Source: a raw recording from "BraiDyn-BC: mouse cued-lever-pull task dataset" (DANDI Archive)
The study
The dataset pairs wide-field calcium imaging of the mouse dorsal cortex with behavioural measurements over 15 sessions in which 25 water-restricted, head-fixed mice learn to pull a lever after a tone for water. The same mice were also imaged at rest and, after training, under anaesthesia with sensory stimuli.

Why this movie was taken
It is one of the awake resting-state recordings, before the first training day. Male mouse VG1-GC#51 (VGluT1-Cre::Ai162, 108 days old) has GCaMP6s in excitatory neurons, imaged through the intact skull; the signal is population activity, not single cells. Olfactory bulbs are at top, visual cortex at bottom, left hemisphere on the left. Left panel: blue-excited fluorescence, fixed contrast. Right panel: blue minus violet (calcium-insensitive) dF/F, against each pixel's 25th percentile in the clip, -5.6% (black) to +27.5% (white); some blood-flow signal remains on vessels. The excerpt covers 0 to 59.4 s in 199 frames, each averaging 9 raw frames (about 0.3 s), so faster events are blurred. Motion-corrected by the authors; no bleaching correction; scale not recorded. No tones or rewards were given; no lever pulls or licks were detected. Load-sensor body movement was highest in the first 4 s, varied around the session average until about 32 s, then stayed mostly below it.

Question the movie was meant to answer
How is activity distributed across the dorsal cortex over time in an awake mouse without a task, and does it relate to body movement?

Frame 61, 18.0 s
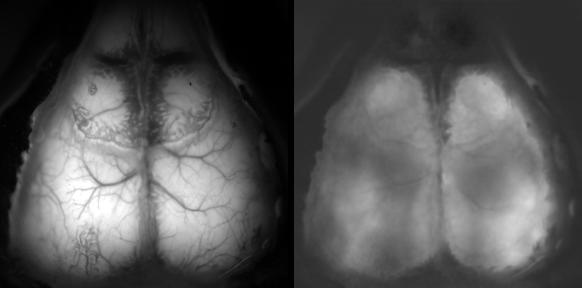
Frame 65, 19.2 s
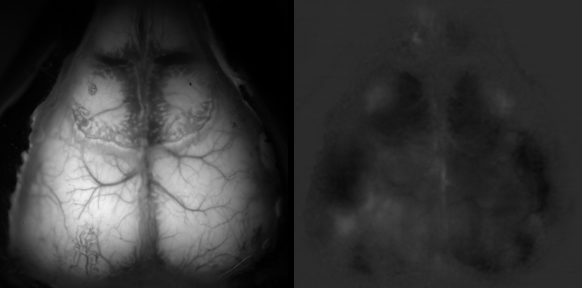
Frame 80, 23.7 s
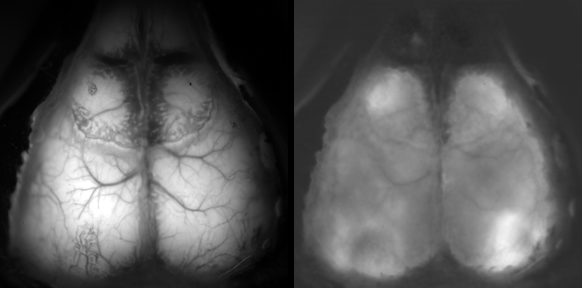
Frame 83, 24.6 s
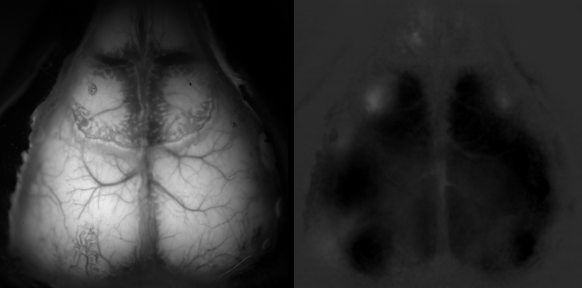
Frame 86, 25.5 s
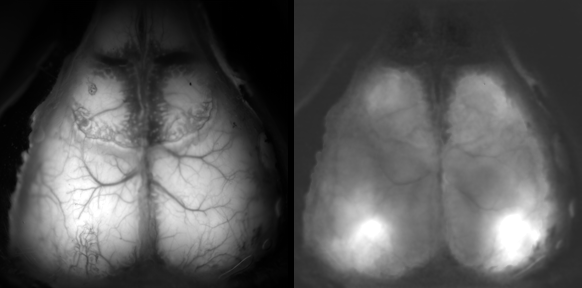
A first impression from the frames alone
Frequent, very brief, near-cortex-wide bursts in a VGluT1-Cre::Ai162 mouse. Seen: excitatory calcium rises across both hemispheres within 0.3-0.6 s and collapses as fast (18.0, 23.7, 25.5, 27.0, 34.8 s), about 16 times in the minute by the notes. Other excerpts compared in the summary showed few or none as brief and widespread. Known: some GCaMP6 mouse lines have epileptiform events. Inference: either an animal-specific hypersynchronous state or an unusual quiet-wake regime. Varied start regions and strong visual involvement weaken a single-focus epileptic reading but do not exclude it. This matters because it could contaminate resting-state connectivity in this mouse.

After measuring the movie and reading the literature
Brief cortex-wide bursts in an untrained resting mouse
In a one-minute clip of one awake mouse sitting without a task, nearly the whole upper surface of the cortex lit up for about half a second 16 times; one of two other resting mice did so five times, although the dataset's authors report no abnormal brief, large events, and what causes the bursts is untested.

The cause of these bursts cannot be settled here: there is no LFP, no full-rate data, no pupil or face video, and only one minute per session. What can be settled is that they are there.

In this minute the resting VGluT1-Cre::Ai162 mouse GC51 did something beyond the usual slow regional drift. Sixteen times, nearly all of the dorsal cortex of both hemispheres rose together (prominence 6-17% dF/F) and on average was back at baseline 0.6 s later. Frontal, lateral, retrosplenial and visual cortex took part, the two sides co-varied, and the largest rise was visual in 11 of 16. In-plane motion, lamp flicker and the violet subtraction do not explain them. Averaging to 0.3 s cannot invent a bilateral jump, but it can fuse a fast wave into one flash, and scattered light may widen it.

The count needs care. Surrogates with the same spectrum yield a similar number of narrow peaks, so the distinctive fact is the fast, large global fluctuation: 56% of power above 0.4 Hz against 7-13% in the other five clips. The width cut-off is mine, and task clips do contain wider near-cortex-wide rises (1.27 and 1.67 s).

The idea that it is peculiar to this animal fails. GC117 at rest has five such bursts, one larger than any here; GC60 at rest has at most one marginal event; two task clips of GC51 and one anaesthetised mouse have none. So 2 of 3 resting clips and 0 of 2 task clips, with rest and task confounded with date, age and training.

Two accounts remain. One is a synchronised untasked state (about 47%). Movement does not support it well: GC51's bursts are no commoner at low load-sensor movement, and GC117's five low-movement bursts are compatible with chance. The other is the interictal-like activity that Steinmetz et al. described in GCaMP6 lines (about 38%): GC51 matches in time course, rate and narrow cluster, but not in map, since its bursts vary (median r 0.57) and favour visual cortex, where published events are usually weak. GC117's frontal, more similar bursts sit nearer the published form.

The source paper says its animals showed no aberrant short-duration, large-amplitude activity, citing Steinmetz and Fig. S2a,b; that figure was not available, so whether rest was screened is unknown. Removing burst frames lowers mean regional correlation from 0.70 to 0.53, outside 0.65-0.75 for random exclusions, though choosing high-signal frames lowers it partly by construction.

Next test: width against prominence at 30 Hz over all sessions of the 25 mice, with pupil video.

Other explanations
1. Epileptiform (interictal-like) events of GCaMP6 lines, about 38%. For: duration, amplitude, bilaterality, 0.27 Hz rate and 1.2 s minimum spacing resemble Steinmetz et al. (0.1-0.5 Hz, 0.5-1 s refractory, >10% dF/F, distinct prominence/width cluster); Ai162 carries tTA2; 1 of 5 Slc17a7-Cre;Camk2a-tTA;Ai93 mice was affected. GC117's are frontal/anterolateral and more alike (r 0.87, n=5), nearer the published map. Against: GC51's vary and are visual-dominant in 11 of 16, while published events are usually weak or absent in visual cortex; none in 2 min of task; the authors report none. Untested: LFP.
2. Responses to small unrecorded movements, whisking, startle or sound, about 12%. For: no video here and the load sensor is in 2 s bins; one GC117 burst (20.1 s) follows a lever pull at 18.7-18.9 s. Against: GC51's burst rate does not follow the load sensor.
3. Optical, motion or blood-flow artefact, about 3%: against it, sub-pixel stability, flat olfactory bulb, same jump in blue alone. Axial motion was not measured.

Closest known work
Nearest opened: PMC5604087 (Steinmetz 2017). Same: brief, large, bilateral, widespread events at 0.1-0.5 Hz in GCaMP6 mice, the prominence/width test, and the warning that they dominate cross-region correlations. Differs: no Ai162 mice in the tables read, mainly frontal/anterolateral, stereotyped within a recording, LFP-verified. Left as new: such-looking events in 2 Ai162 mice, visual-dominant in one, in a dataset reported free of them.
PMC6086366 (Daigle 2018, Ai162): tried, not readable.
PMC10592480 (opened): low arousal at rest raises bilateral fluctuations, mainly anterolateral frontal, and lowers front-back correlation. Differs: Thy1-jRGECO1a; here the bursts raise front-back correlation, which does not match.
PMC10089924 (opened): low arousal goes with bi-hemispheric synchrony; not cortex-wide bursts.
PMC5550430 (search entry only): drug-induced focal interictal events in V1.
PMC13738511 (abstract only): a rest mode in cortex-wide imaging predicts lever pulls; not brief bursts.

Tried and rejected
First script failed on a formatting error, redone as a check. Illumination flicker, in-plane motion, duplicate frames, violet-subtraction artefact: rejected. Bursts commoner at low movement in GC51: not found. Event count above a phase-randomised null: not found. Single-focus origin: the strongest region varies, but 0.3 s frames cannot show onset order, so 'varied start regions' is untestable here. 'Animal-specific': contradicted by GC117. Searches found no Ai162-specific report. Not run: 30 Hz onset order, scattered-light model, axial motion, amplitude-matched exclusion control, pupil, LFP, other sessions.

